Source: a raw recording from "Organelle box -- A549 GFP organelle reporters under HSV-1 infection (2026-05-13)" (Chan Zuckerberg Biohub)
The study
Live A549 human lung adenocarcinoma cells, each well carrying one GFP-tagged organelle marker, are filmed uninfected or infected with mCherry-tagged herpes simplex virus 1 (HSV-1).

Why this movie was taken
It is one of 16 infected fields (MOI 3, well C5) with GFP-RAB11A; 9 uninfected fields (well D5) are the control. The collection pairs organelle reporters with label-free, DNA and virus images over time. This field was not chosen for what it shows and may be uneventful. Four panels: top left, GFP-RAB11A, a recycling endosome marker (maximum projection, may not span the whole cell depth); top right, label-free phase reconstructed from brightfield, one plane; bottom left, viral mCherry, which fills infected cells, one plane; bottom right, Hoechst (DNA), one plane. Spinning-disk confocal; 0.352 µm per pixel. Eight frames, every 3 h from 0 to 21 h after virus addition; cells can move, divide or detach unseen between frames. Contrast is fixed, with gamma 0.7 for fluorescence; the brightest parts can saturate. Bleaching, drift and focus are not corrected. Fields of one well may overlap and are not independent replicates.

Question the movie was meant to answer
Do the RAB11A signal, cell shape, nuclear DNA and viral mCherry change over 21 h after virus addition, and if so when and in which cells?

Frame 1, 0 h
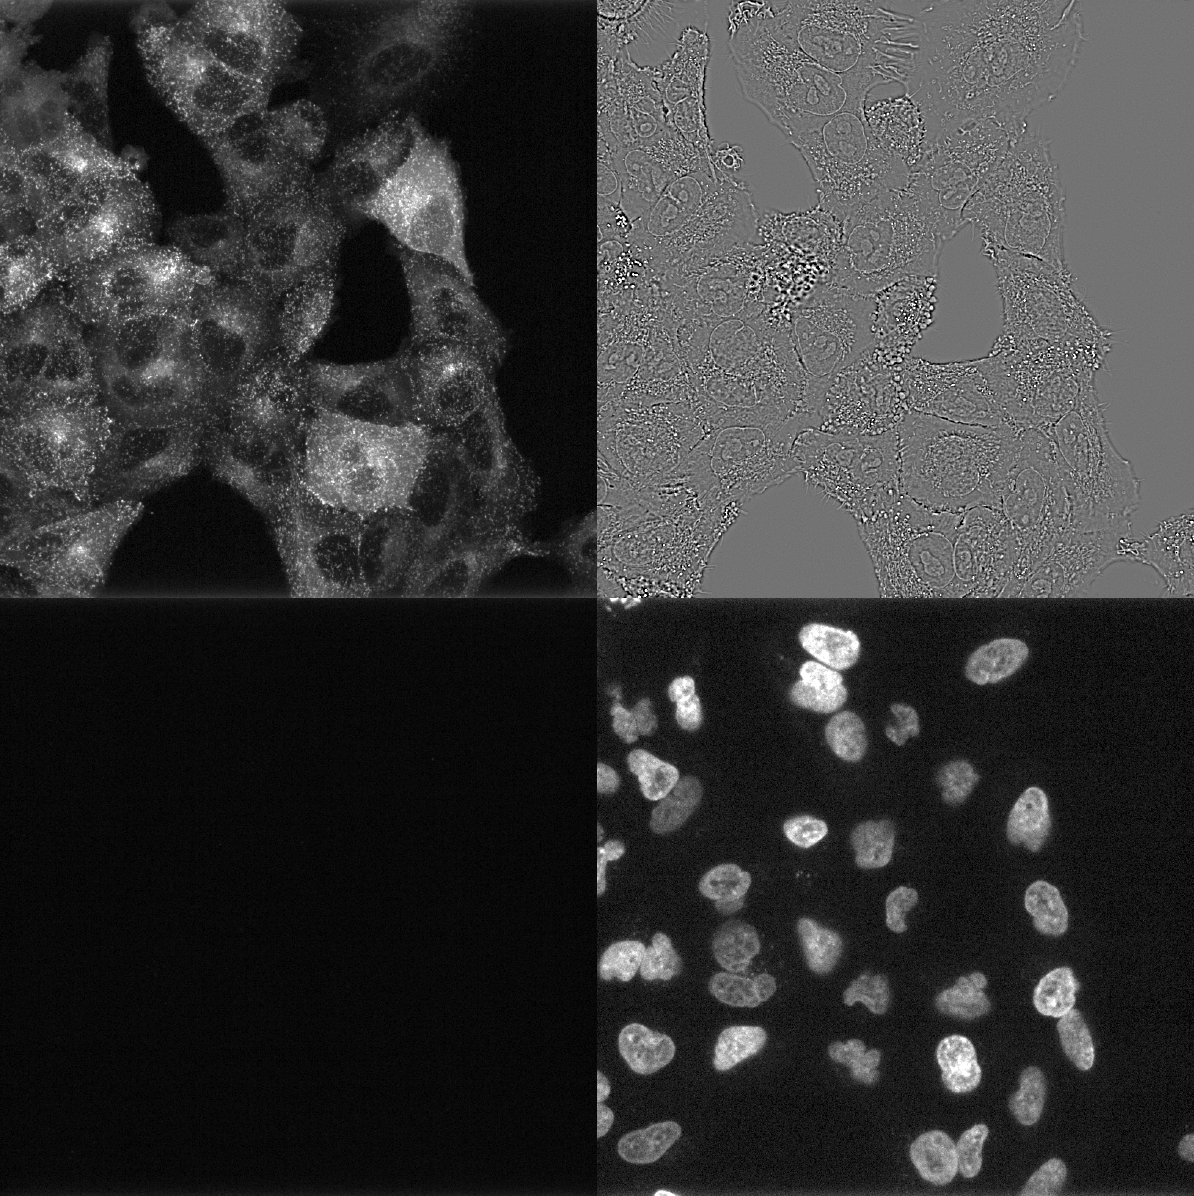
These A549 lung carcinoma cells grow as a patchy epithelial sheet with open gaps, and their recycling endosomes carry GFP-RAB11A. RAB11A is a small GTPase: when GTP-bound, it recruits motor adaptors and tethers that return internalised receptors and membrane to the surface, typically from a compartment near the centrosome. That arrangement is visible now, as many cells hold a bright juxtanuclear RAB11A cluster plus puncta scattered out to the cell edge. A few cells have a stronger, more diffuse signal, probably because they express more reporter and have more of it in the cytosol.

HSV-1 is known to fuse with the cell, send its capsid along microtubules to the nucleus, and transcribe and replicate its DNA there; new capsids later acquire their envelope from cytoplasmic membranes, for which endocytic-recycling membranes have been proposed as a source. The experiment asks whether this disturbs RAB11A traffic, nuclei and cell shape.

At 0 h no cell shows mCherry above background, as expected before viral genes are expressed, so this is the baseline. Most cells are flat and spread, with visible nucleoli. Several nuclei are already lobed and a few cells are densely granular, so neither feature can later be taken as infection damage by itself.

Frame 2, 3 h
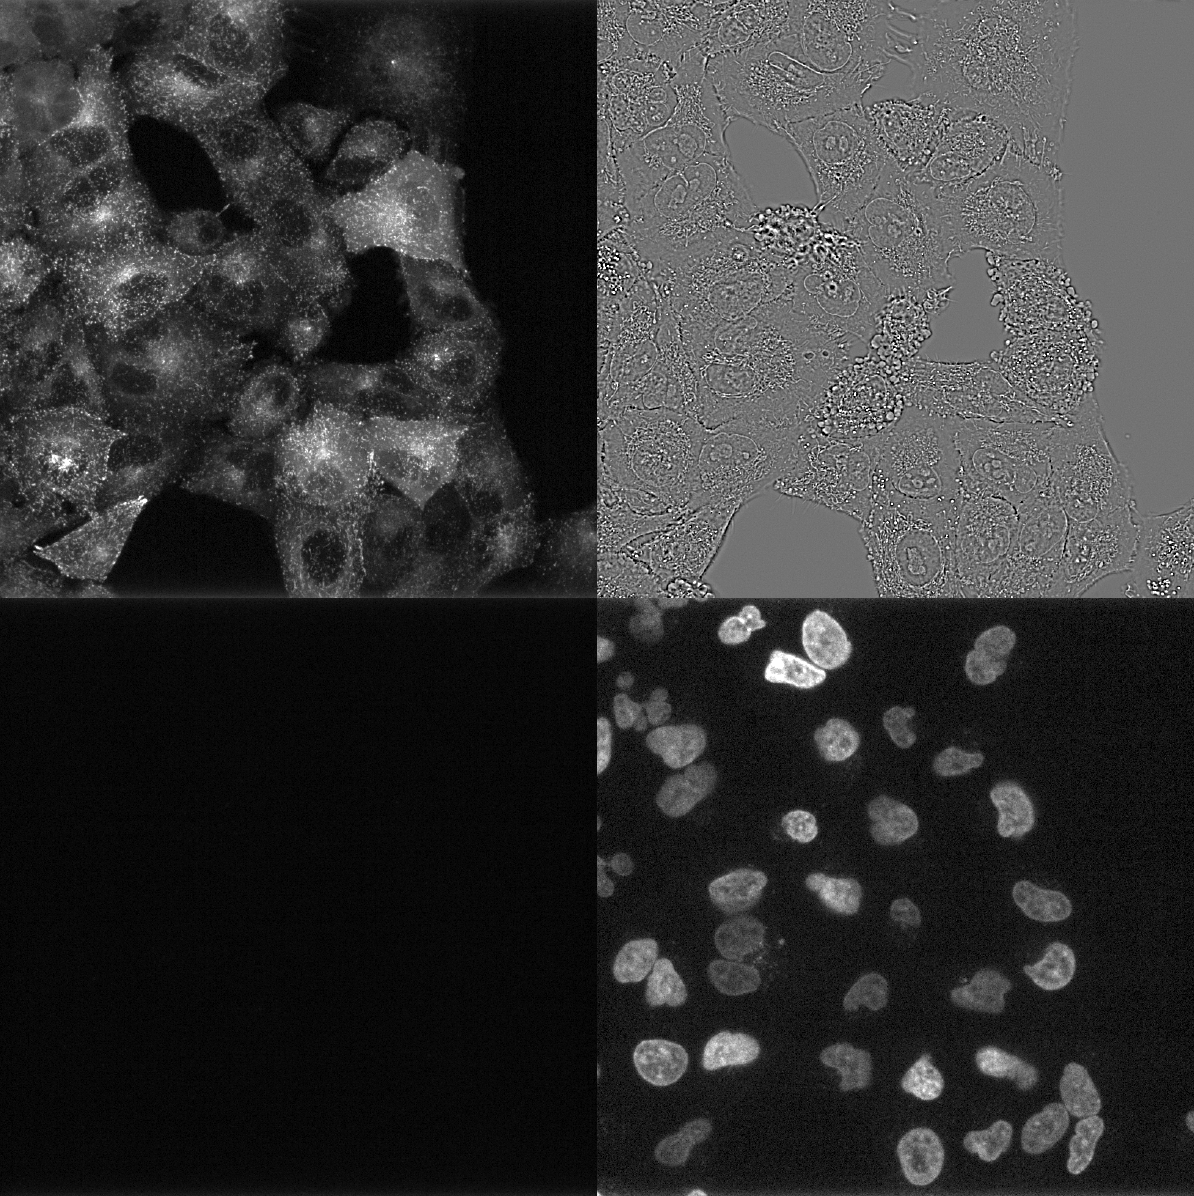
The cells are still behaving as a living, motile epithelium, with no detectable viral gene product. No cell shows mCherry above background, so any infection is either before reporter expression or below detection; entry and early transcription could be under way unseen.

One strongly labelled cell has probably divided: where it held a single nucleus at 0 h, two adjacent cells with similarly high RAB11A signal now each hold one smaller nucleus. Bright RAB11A spots lie along their shared border, which fits its known role in delivering membrane for abscission, though the division itself fell between frames. Elsewhere juxtanuclear clusters and peripheral puncta persist, so recycling endosomes are not broadly dispersed.

Four cells beside the central gap are now densely beaded with bumpy outer edges, probably membrane blebs. The two on one side already carried such beads at 0 h, when virus had only just been added, while the pair across the gap has newly joined them. Uninfected fields also contain bubbly cells at 0 h, so beading is not specific to HSV-1, although early infection could add to it. Nuclei shift and change outline, but show no consistent loss or rearrangement of DNA.

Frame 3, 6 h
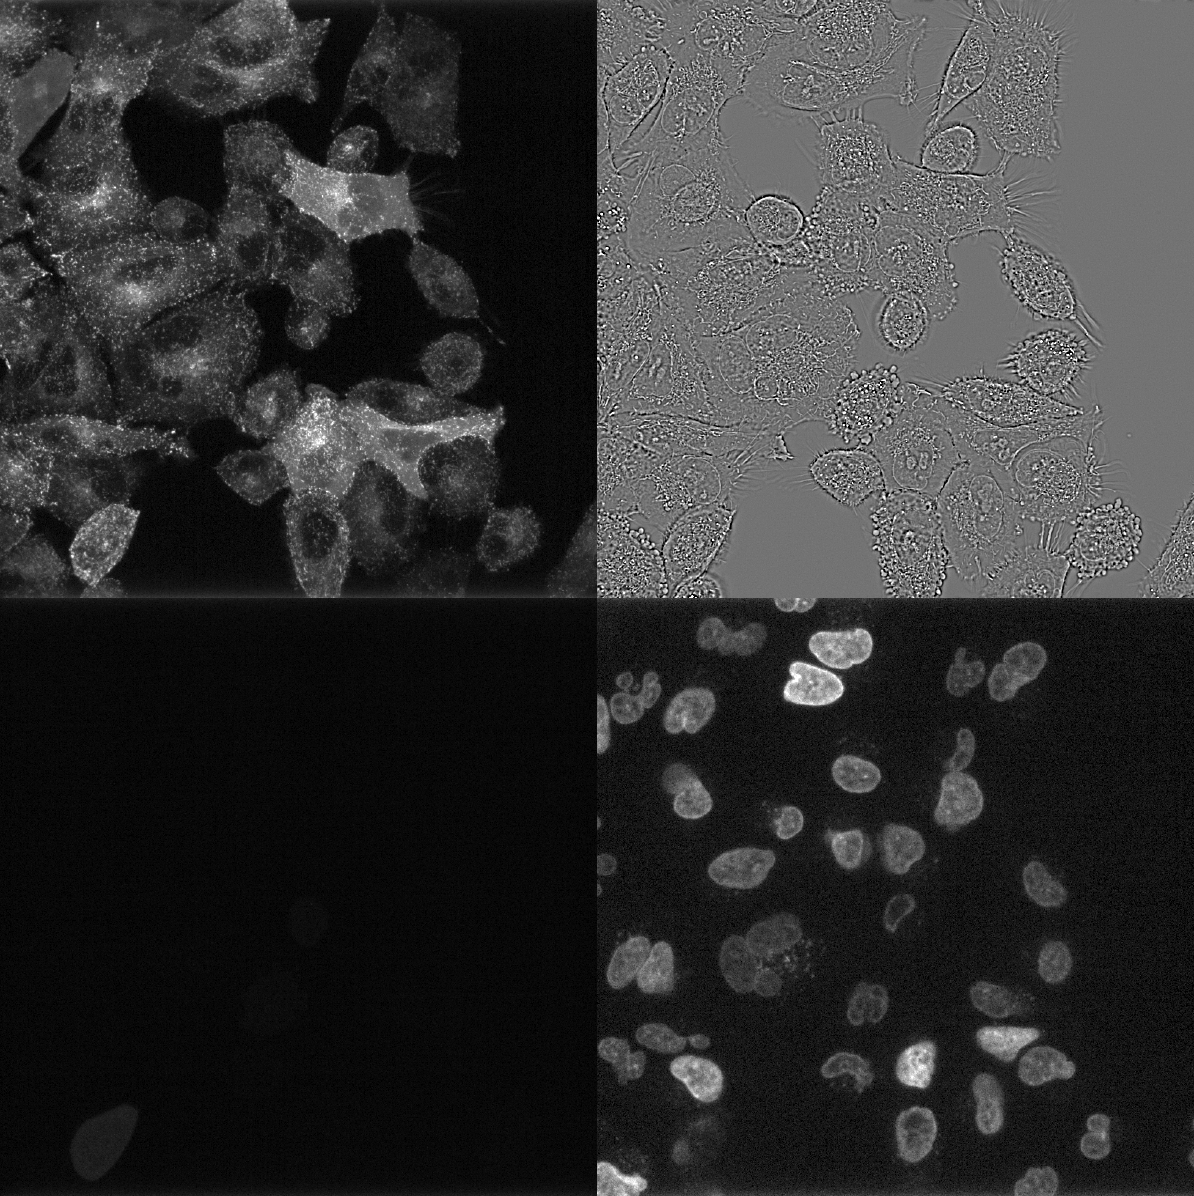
Viral gene expression is now detectable in a few cells. One compact, RAB11A-rich cell in the lower left has clear mCherry, and two small cells left of the central gap have barely detectable signal. Both of these faint cells carried beads from 0 h, before viral genes could act, and the beaded pair across the gap is still mCherry-negative, so beading cannot yet be used to pick out infected cells.

The wider response is retraction: many mCherry-negative cells also shrink or round up, opening gaps and leaving thin fibres still attached to the substrate. The area covered by RAB11A-labelled cells falls from about 68% to 59% of the field since 3 h, whereas uninfected fields hold or gain cover over the same hours. That favours infection below detection, or another effect of virus exposure, over a stress shared by all wells. Actin contraction and weakened adhesion probably drive it.

In both faintly positive cells, and in a neighbour without detectable mCherry, DNA now outlines a dim nuclear interior. This resembles the chromatin margination known for HSV-1, though a single plane cannot prove it. RAB11A puncta and juxtanuclear clusters persist in spread cells; the smoother signal in rounded cells may partly reflect their thickness.

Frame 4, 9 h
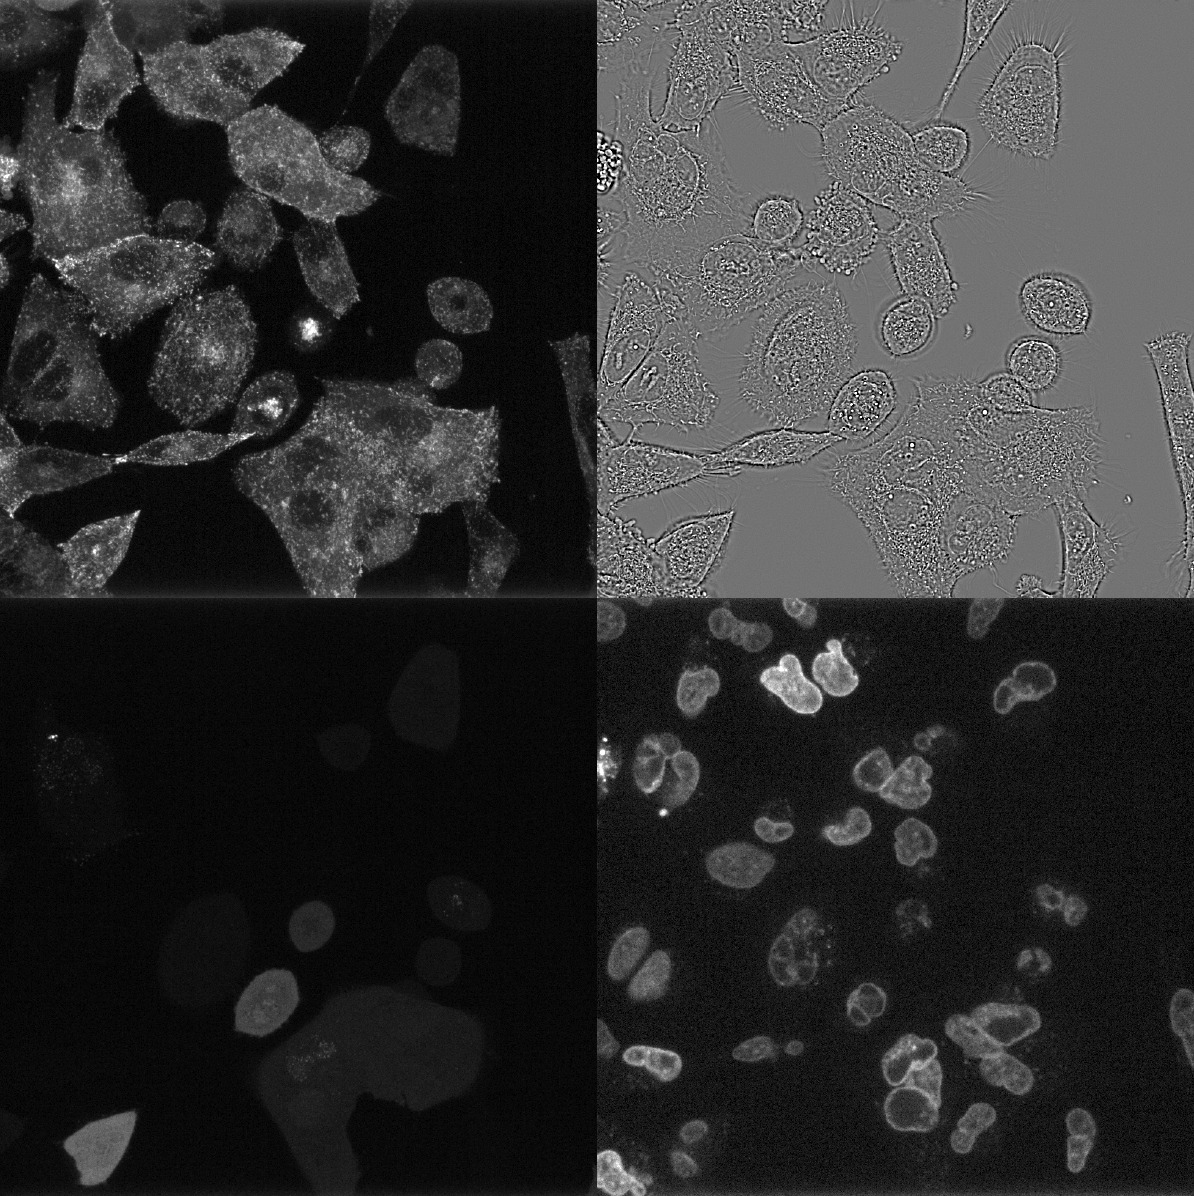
Infection has become widespread, and some cells may have fused. In the lower cluster, neighbours that differed sharply in RAB11A at 6 h now form one broad sheet with nearly even RAB11A and mCherry around several nuclei, as if cytoplasm had mixed. HSV-1 glycoproteins gB, gD and gH/gL can drive such fusion in other cells. Tightly apposed cells that switched on the reporter together would look similar, however, so one shared cytoplasm is not proved. Adjoining cells beneath the sheet stay mCherry-negative and have not joined.

The two cells faintly positive at 6 h are now bright and rounded, and their RAB11A has collapsed into one compact mass with few peripheral puncta. Trapped recycling or altered microtubule transport could explain this, but the earliest mCherry-positive cell keeps its scattered puncta, so the response varies. Retraction continues, with labelled cells now covering about 50% of the field.

Several mCherry-positive cells, and the sheet, now have nuclei with rims or strands of DNA around dim spaces, fitting viral replication compartments that displace chromatin. Over one nucleus of the sheet mCherry is already granular, so it is not a simple fill everywhere. The beaded pair across the gap has turned faintly positive, so its beading may have been early infection after all.

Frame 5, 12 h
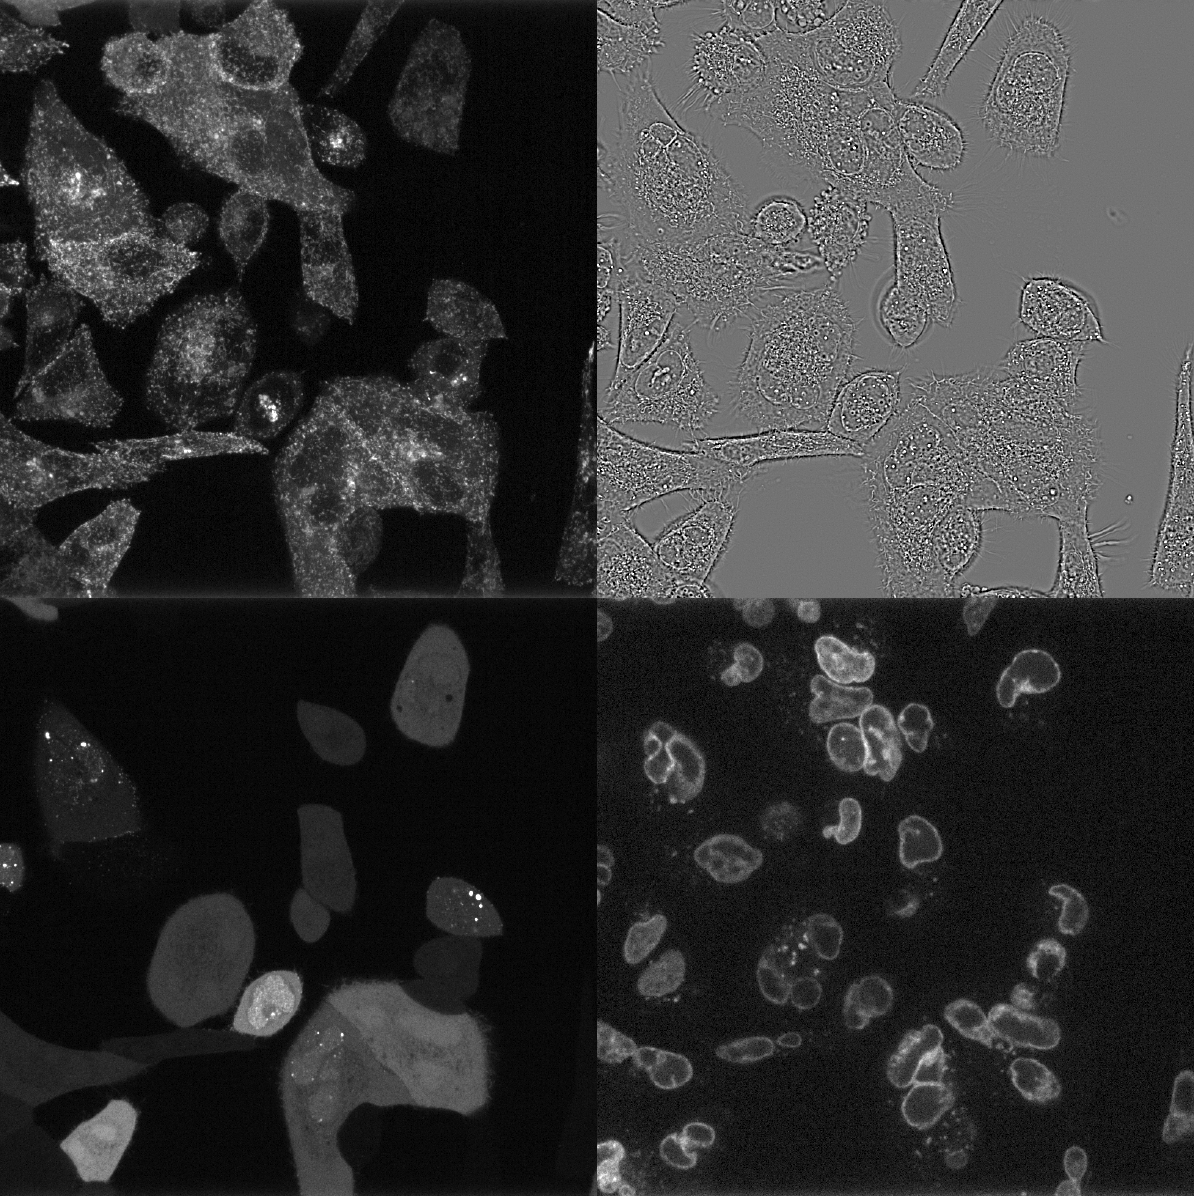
Viral gene expression is now spreading and strengthening: the isolated upper-right cell, the large central cell and several neighbours have gained clear mCherry. Some positive cells also form bright mCherry foci, possibly aggregates or lysosomes, since mCherry resists acid. In the compact cell beside the lower sheet, intense granular mCherry now overlies the nucleus instead, suggesting a structured nuclear pool.

A sharp mCherry step along a RAB11A-lined border splits the lower sheet into at least two compartments. Each appears to hold several nuclei, so fusion within each remains possible. A cell tucked under the sheet has become faintly positive. In the upper cluster, mCherry-negative neighbours now form a broad, even RAB11A sheet around gathered nuclei, which suggests fusion but could be overlap.

More nuclei show DNA rims around dim interiors, including some in mCherry-negative cells, so replication may precede detectable reporter. RAB11A is newly compacted in a positive cell beside the upper sheet, while one small rounded cell has lost its bright mass even as its mCherry rises. The cell has therefore kept its cytoplasm, and its recycling membranes have probably dispersed or been lost. The pair across the gap has partly re-spread, so rounding is not one-way.

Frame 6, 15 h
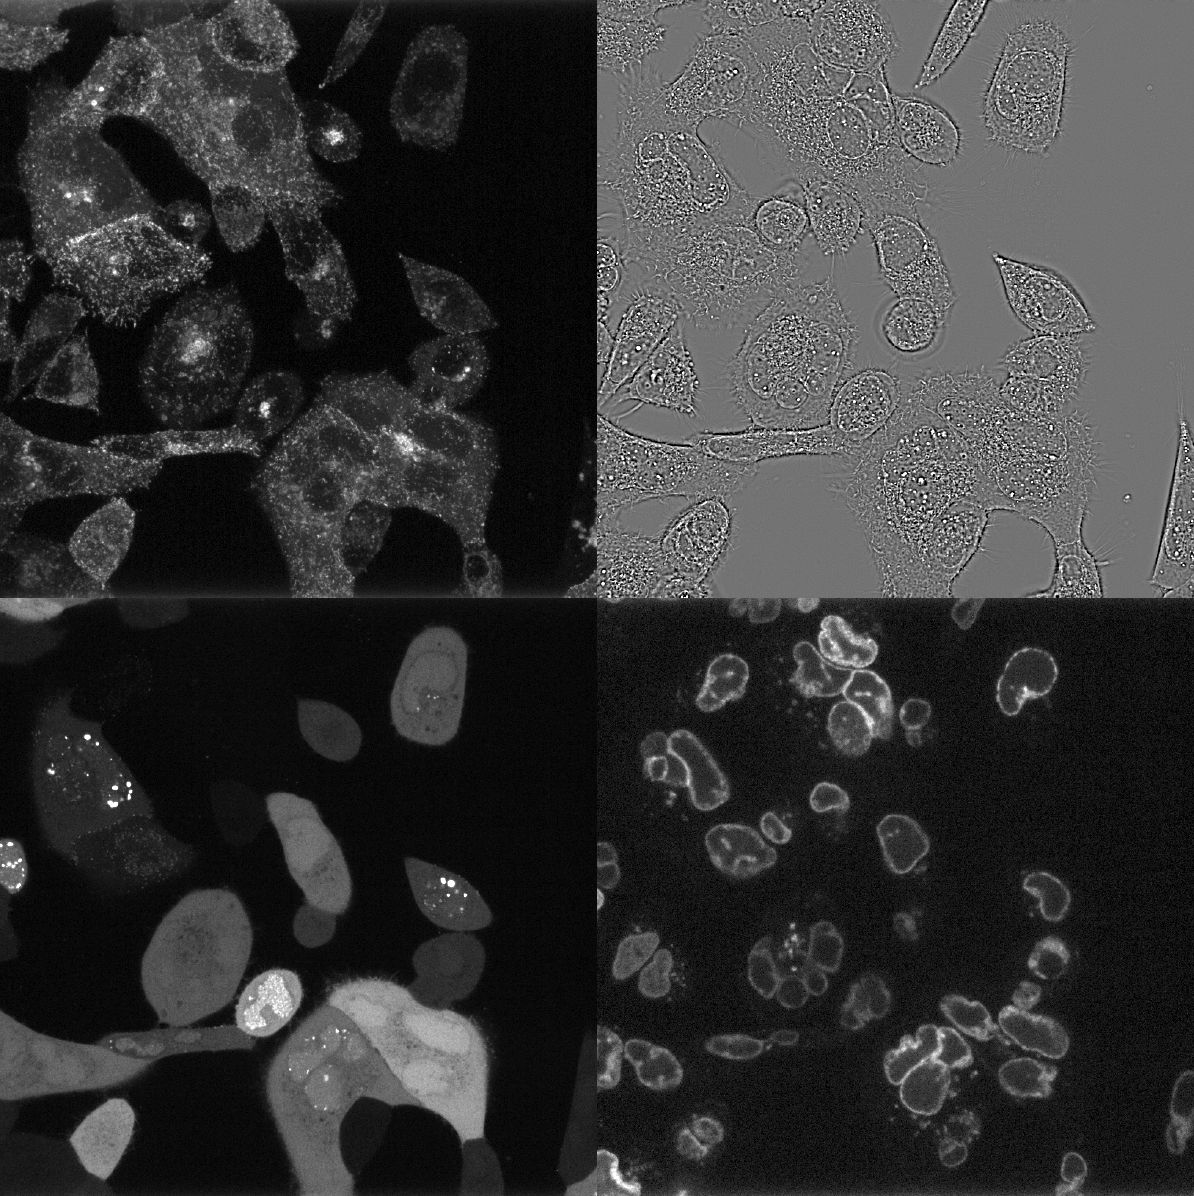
Infected cells are moving deeper into viral gene expression. mCherry rises strongly in the elongated central cell and the spindle-shaped lower cell, and further in cells already positive, including the RAB11A-bright neighbour below the triangular cell; the small cell beside the elongated one and the cell at the sheet's lower tail become faintly positive. In several cells the nuclei now stand out above the cytoplasm, perhaps because mCherry enters nuclei while organelles exclude it outside. The compact cell beside the lower sheet keeps its intense, granular mCherry over the nucleus, and the bridging spindle cell now shows the same pattern faintly, so a structured nuclear pool is not confined to one cell.

More nuclei are enlarged and thin-rimmed, notably in the triangular cell, whose nuclear section grows from roughly 190 to 230 µm², consistent with expanding replication compartments.

RAB11A has tightened into a central cluster between the nuclear profiles of the large oval cell, where a spot under a tenth of the cell's area now holds about a third of the signal, up from about a quarter. The sheet's brighter half changes similarly, probably by transport toward gathered centrosomes; peripheral puncta persist. The border between the sheet's halves still blocks mCherry mixing. A rounded upper-left cell has flattened again, so retraction remains reversible, and no cell clearly lyses.

